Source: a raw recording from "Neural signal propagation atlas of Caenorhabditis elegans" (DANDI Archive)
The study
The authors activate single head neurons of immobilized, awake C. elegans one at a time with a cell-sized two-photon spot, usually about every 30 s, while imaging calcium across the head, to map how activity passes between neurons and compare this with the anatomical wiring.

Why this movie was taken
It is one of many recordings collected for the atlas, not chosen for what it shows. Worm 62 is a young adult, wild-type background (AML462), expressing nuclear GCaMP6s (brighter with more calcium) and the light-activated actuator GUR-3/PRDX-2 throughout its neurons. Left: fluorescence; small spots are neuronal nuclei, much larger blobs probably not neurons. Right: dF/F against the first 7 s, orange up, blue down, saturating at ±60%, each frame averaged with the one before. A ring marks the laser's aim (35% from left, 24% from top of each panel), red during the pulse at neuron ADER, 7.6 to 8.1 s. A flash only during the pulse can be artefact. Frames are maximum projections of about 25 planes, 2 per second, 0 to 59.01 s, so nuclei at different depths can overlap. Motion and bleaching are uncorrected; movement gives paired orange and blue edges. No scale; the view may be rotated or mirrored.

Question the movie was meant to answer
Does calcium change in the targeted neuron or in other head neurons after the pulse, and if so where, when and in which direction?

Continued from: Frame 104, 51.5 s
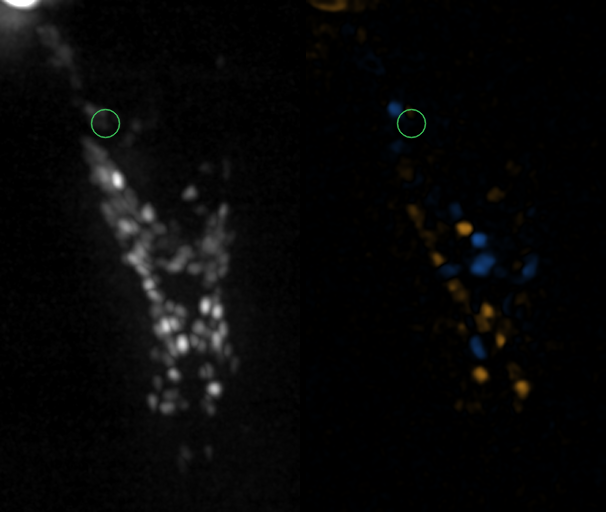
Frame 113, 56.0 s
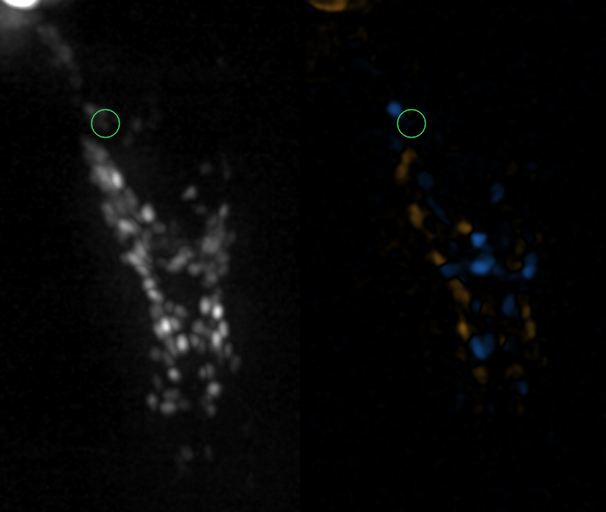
The late burst in the far ganglia is dying away, while ADER stays at rest about 48 s after the pulse. The two far-end neurons lose most of their excess by 56.0 s: one swings weaker at 53.0 s, recovers and then fades, while the other declines from 52.0 s to slightly below its mean and dims in raw fluorescence. The isolated nucleus, raised with them near 50 s, also fades, swinging above its mean until about 54.0 s and lowered by 56.0 s. All three brightened within about a second around the twitch and decay over several seconds after the head has returned, as calcium clearance through nuclear GCaMP6s would look. A spontaneous event linked to the contraction is therefore the likeliest reading, with sampled depth adding the uneven swings.

The two adjacent raised nuclei also fade, so they were a transient pair. A neighbouring low spot broadens by 56.0 s as a bright nucleus there dims, perhaps losing calcium or leaving focus.

The ADER-side arm remains raised along its outer margin and lowered inside. The large and small nuclei between the arms stay low throughout.

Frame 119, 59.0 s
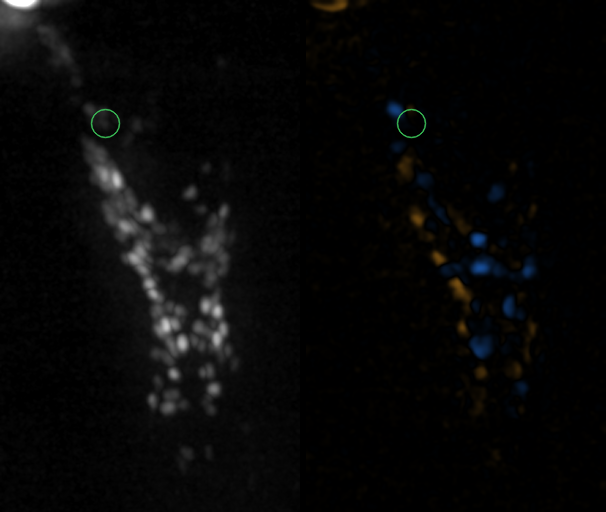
ADER ends the recording at rest, about 51 s after the pulse, with no renewed calcium rise. The adjoining bright nucleus on its gut side has dimmed steadily since about 25 s, to little more than half its starting brightness, without shifting sideways; reduced activity, local bleaching or depth drift could each do this.

The head is probably sampled briefly at a different depth and returns. At 57.0 to 57.5 s the low spot in the far ganglia splits into a lowered and a raised side as the nucleus there brightens in raw fluorescence, and the isolated nucleus loses its dip; both revert by 58.0 to 58.5 s, too fast for nuclear GCaMP6s. My suggestion at 56.0 s that this far nucleus was losing calcium is therefore weaker than a focus change.

The small and large nuclei between the arms stay low, the large one shallower during that moment, while the small one's ADER-side neighbour fades by 59.0 s. Overall, ADER's slow rise and clearance and the slower rise of the spot beside it follow the pulse most clearly. The candidate partner's gradual rise and the small nucleus's lasting drop also began within seconds of it and remain possible downstream effects, unproven by one stimulation.

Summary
Neurons in the worm's head signal through voltage changes that admit calcium, which nuclear GCaMP6s reports with a lag, and pass activity on by synapses, gap junctions and slower diffusing transmitters. ADER, a dopaminergic mechanosensory neuron, was quiet before its pulse at 7.6 to 8.1 s. The flash during the light was gone from raw fluorescence by 8.5 s. ADER's calcium then climbed from about 9.5 s, peaked near 14 s at almost four times its resting brightness, fell to half its peak rise by about 24 s and was back at rest by about 45 s without an undershoot. Lingering peroxide drive on GUR-3/PRDX-2 probably prolonged calcium entry, and pumps and exchangers then apparently cleared it.

A spot beside ADER toward the gut rose later, from about 12.5 s, about doubled by 20 to 21 s and faded more slowly. In the far ganglia, a candidate partner climbed gradually from about 9 s to roughly 60% by 26 to 28 s and declined to near rest by about 45 s. A small nucleus between the arms of ganglia, raised just before the pulse, fell from about 10 s to half its resting brightness by 20 s and stayed there; a large one sank from about 28 s. Near 49.5 s the head contracted briefly, and three neurons brightened with it and faded over several seconds. Most one-second flicker was probably sampled depth, since the head barely moved sideways otherwise.

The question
This movie answers the question partly. For the target the answer is clear: ADER's calcium rose after the pulse, outlasted the light by tens of seconds and decayed, as the frames at 16.0, 17.5, 29.0 and 45.0 s show. The dF/F display saturates, but raw fluorescence gives the peak.

For other cells the answer is uncertain. The spot beside ADER increased most clearly (16.0 to 38.5 s), but may be a coupled cell, one reached by the light, or part of ADER. The candidate partner increased and the small nucleus decreased, both within seconds of the pulse. However, the candidate was drifting upward and the small nucleus was already active before it, and in other recordings of this dataset a similar minority of nuclei change this much. Without repeats, none can be firmly linked to ADER.

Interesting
First, ADER's calcium kept building for about 6 s after a half-second pulse and took about 37 s to clear. This could reflect persistent GUR-3/PRDX-2 signalling, intrinsic regenerative calcium entry or slow nuclear reporting. I am confident of the time course, not the cause. Varying pulse length and imaging cytoplasmic calcium or voltage would separate them.

Second, the spot beside ADER lagged it by several seconds and outlasted it. Electrical or synaptic coupling, direct excitation by stray light, or another compartment of ADER could explain this. I am confident that its time course differs, not of its identity. A single-cell marker and pulses aimed just beside ADER would test it.

Third, the small nucleus fell while ADER rose but stayed low after ADER recovered. This could be lasting dopaminergic inhibition, an ended spontaneous state, or depth drift. My confidence in inhibition is low. Repeated and sham pulses, a calcium-insensitive nuclear marker and dopamine-deficient *cat-2* mutants would test it.

Fourth, the candidate partner rose gradually from soon after the pulse and peaked more than 10 s after ADER. Slow extrasynaptic or multi-step signalling is possible, with low confidence. Identifying the cell, repeating the pulse and comparing *unc-31* mutants, defective in dense-core vesicle release, would help.

